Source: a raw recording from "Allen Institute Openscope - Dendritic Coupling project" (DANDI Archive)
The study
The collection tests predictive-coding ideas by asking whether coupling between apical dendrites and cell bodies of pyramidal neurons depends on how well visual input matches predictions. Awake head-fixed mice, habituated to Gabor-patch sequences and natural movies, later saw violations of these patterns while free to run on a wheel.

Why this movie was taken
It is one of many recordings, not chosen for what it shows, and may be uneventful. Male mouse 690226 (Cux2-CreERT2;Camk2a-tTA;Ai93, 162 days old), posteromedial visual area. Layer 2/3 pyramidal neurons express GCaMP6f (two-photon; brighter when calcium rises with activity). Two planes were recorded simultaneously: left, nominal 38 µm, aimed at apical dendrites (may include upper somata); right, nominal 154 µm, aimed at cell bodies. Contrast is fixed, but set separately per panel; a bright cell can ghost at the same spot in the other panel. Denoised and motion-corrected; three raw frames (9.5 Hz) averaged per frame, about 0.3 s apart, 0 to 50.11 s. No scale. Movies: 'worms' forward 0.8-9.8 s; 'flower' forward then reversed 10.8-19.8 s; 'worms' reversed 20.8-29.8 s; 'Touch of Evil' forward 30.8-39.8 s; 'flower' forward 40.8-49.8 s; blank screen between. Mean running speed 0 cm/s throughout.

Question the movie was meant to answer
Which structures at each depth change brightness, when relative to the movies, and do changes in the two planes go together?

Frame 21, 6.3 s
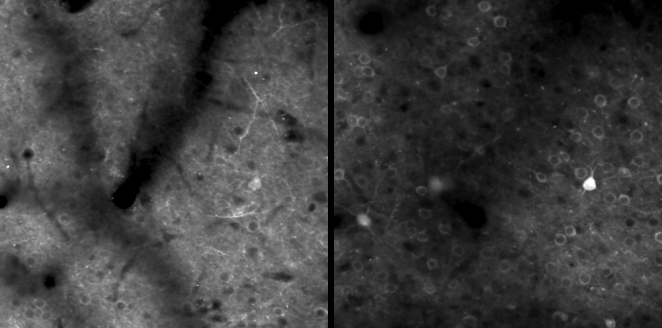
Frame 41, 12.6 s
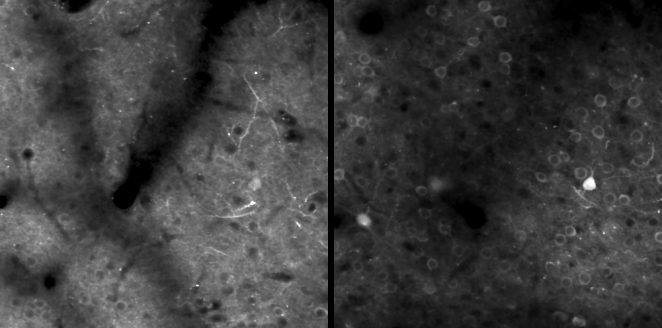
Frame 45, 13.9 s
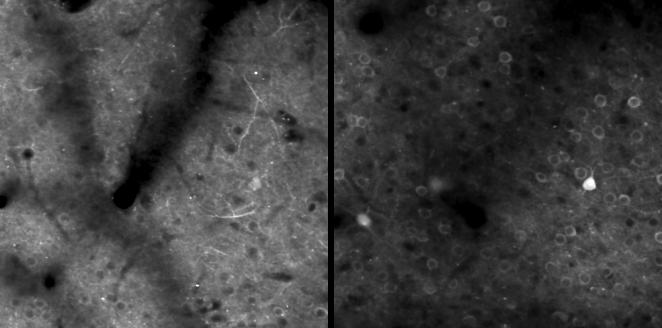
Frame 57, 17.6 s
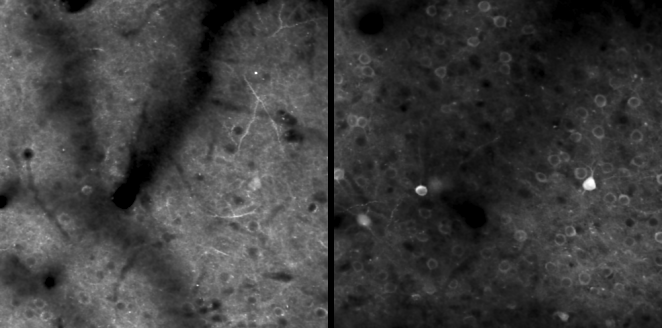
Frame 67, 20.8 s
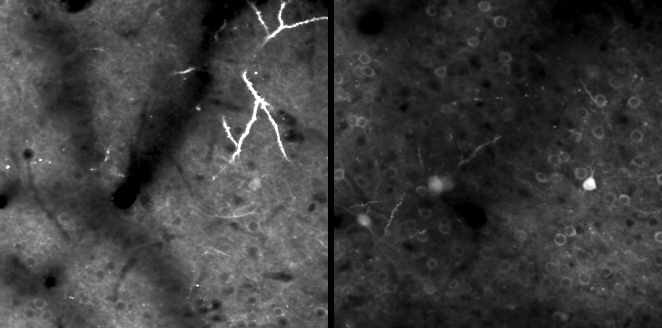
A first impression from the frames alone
A possible recurrent local calcium hot spot on the fork outside its global events. At 5.7 s a small spot on the lower limb is much brighter than the rest of the fork, which is near baseline. A bright point appears at about the same place at 32.8-33.1 s, after the large event has decayed. The notes describe only branch-wide signals. A local synaptic input, spine or calcium-store release could produce such a spot; a bouton of another neuron crossing the limb would look the same. If it is in the fork, this tuft supports both confined and arbor-wide signals.

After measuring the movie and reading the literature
Flickering spot on a dendrite, owner unclear
One point a few micrometres across on or beside a dendrite lit up three times in 50 seconds, once with the rest of the dendrite quiet, but the recording cannot tell whether it belongs to that dendrite or to another cell's fibre touching it.

What decides this finding could not be tested: there is no undenoised data and no structural stack, so whose calcium this is stays open.

What is seen is firm. The fork is part of the apical tuft of a labelled neuron and brightens as a whole several times. One point on its lower limb, always peaking at pixel (240,137) in the frames located, rises three times in 50 s: at 5.7, 11.7 and 32.5 s. Only the first is cleanly confined: the limb on both sides is flat while the spot gains about 1870 units. The second coincides with a weak arbor-wide event and the third rises afresh while a large one fades. With the limb regressed out, the peaks are 14-17 noise units and no separate place on the limb matches them. Motion and plane crosstalk are excluded. Three-frame averaging cannot create a fixed point, though it blurs timing; denoising could sharpen one and is untested. A single optical plane does merge structures lying above and below the limb, and that is the real ambiguity.

The layer is full of compact flickering points. Their density around the fork predicts 2.2 on it and 0.4 recurrent; I found 3 and 1, so chance contact with another cell's fibre is enough. The rise sits about 1 px to one side of the limb, and in 5 of 5 arbor-wide events that side is not brighter than elsewhere on the limb. That test had no positive control and some frames near the display ceiling, and would miss a spine above or below the shaft.

Several measurements go the other way. In the same mouse 20 days earlier the fork carried more puncta than expected (7 against 2.8), as did a looser count here (8 against about 2.8), partly from decaying arbor-wide events. Two of three spot events fall during or after arbor-wide events. No other point shares all three times. A hot point on the side branch that I first read as a crossing fibre has a counterpart in the earlier session (a check alignment), so I dropped it. The spot itself did not recur there: 0 of 1 session.

My judgement (inference): 45% bouton or fibre of another cell, 42% synapse of this dendrite, 7% store release or shaft event, 6% artefact. That this tuft supports both confined and arbor-wide signals is not established.

Neither the dataset record nor the related papers opened report it. Independent spine activity in L2/3 dendrites, and the warning that crossing boutons mimic it, are in print (PMC6821494; also PMC6974354). Nothing general is left as new.

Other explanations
(a) Spine or shaft synapse of this dendrite: about 42%. For: fixed place touching the limb, points (3)-(6) above, and a faint bump on that flank at baseline, which a bouton would also give. Against: chance density suffices, no flank excess in arbor-wide events (a spine above or below the shaft would escape that test). (b) Store release or short shaft event: about 7%. Against: 2-3 px length, about 1 s, off-axis centre. (c) Artefact of denoising, motion or crosstalk: about 6%. Against: fixed place, 3-4 averaged frames, no shift, other plane flat; denoising itself untested. (d) Slow decay of an arbor-wide event: excluded for f19 (limb flat) and by the fresh rise at f102-104; it does explain the near-miss in the earlier session.

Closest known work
Nearest: PMC6821494 (opened by passages). Same reporter line Ai93/GCaMP6f, includes L2/3 cells, awake mice; Figure 2 legend notes independent spine activity in an L2/3 example, Figure 3 quantifies independent spine and dendrite activity; it warns that crossing axons and boutons would appear as independent dendrite or spine activity, and excludes them. Differs: motor cortex, sparse labelling, resolved spines. PMC6974354 (opened by passages): spine signals not correlated with the dendrite (Figure 1-supplement 1), branch-specific events <3%, contamination and unresolved spines named as sources of false local events; L5, V1. PMC5686812 (opened by passages): spine transients on L2/3 apical dendrites after subtracting a scaled shaft signal; motor cortex. PMC10860604, PMC10192216 (passages): no such events in what was read. Left as new: at most one unresolved example in area PM.

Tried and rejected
First puncta detector missed the spot because arbor-wide events swamped it, so its partner count does not include the spot; rebuilt with those frames excluded, it found the spot. Apparent 3-fold enrichment on the fork (8 against about 2.8) fell to 3 against 2.2 after stricter exclusion; the same rule left 7 against 2.8 in the earlier session. Faint points (229,117) and (250,148) looked like a bouton string at f19, but their traces do not follow the spot. I first took a hot point at (229,134) on the side branch at f38 as a crossing fibre; applying the a check alignment by hand puts it at about (220,130) in the earlier session, beside the recurrent point (221,130) there, so it may be a lasting feature of the branch and is no longer used as evidence. One search was refused at the limit, so literature coverage is limited.

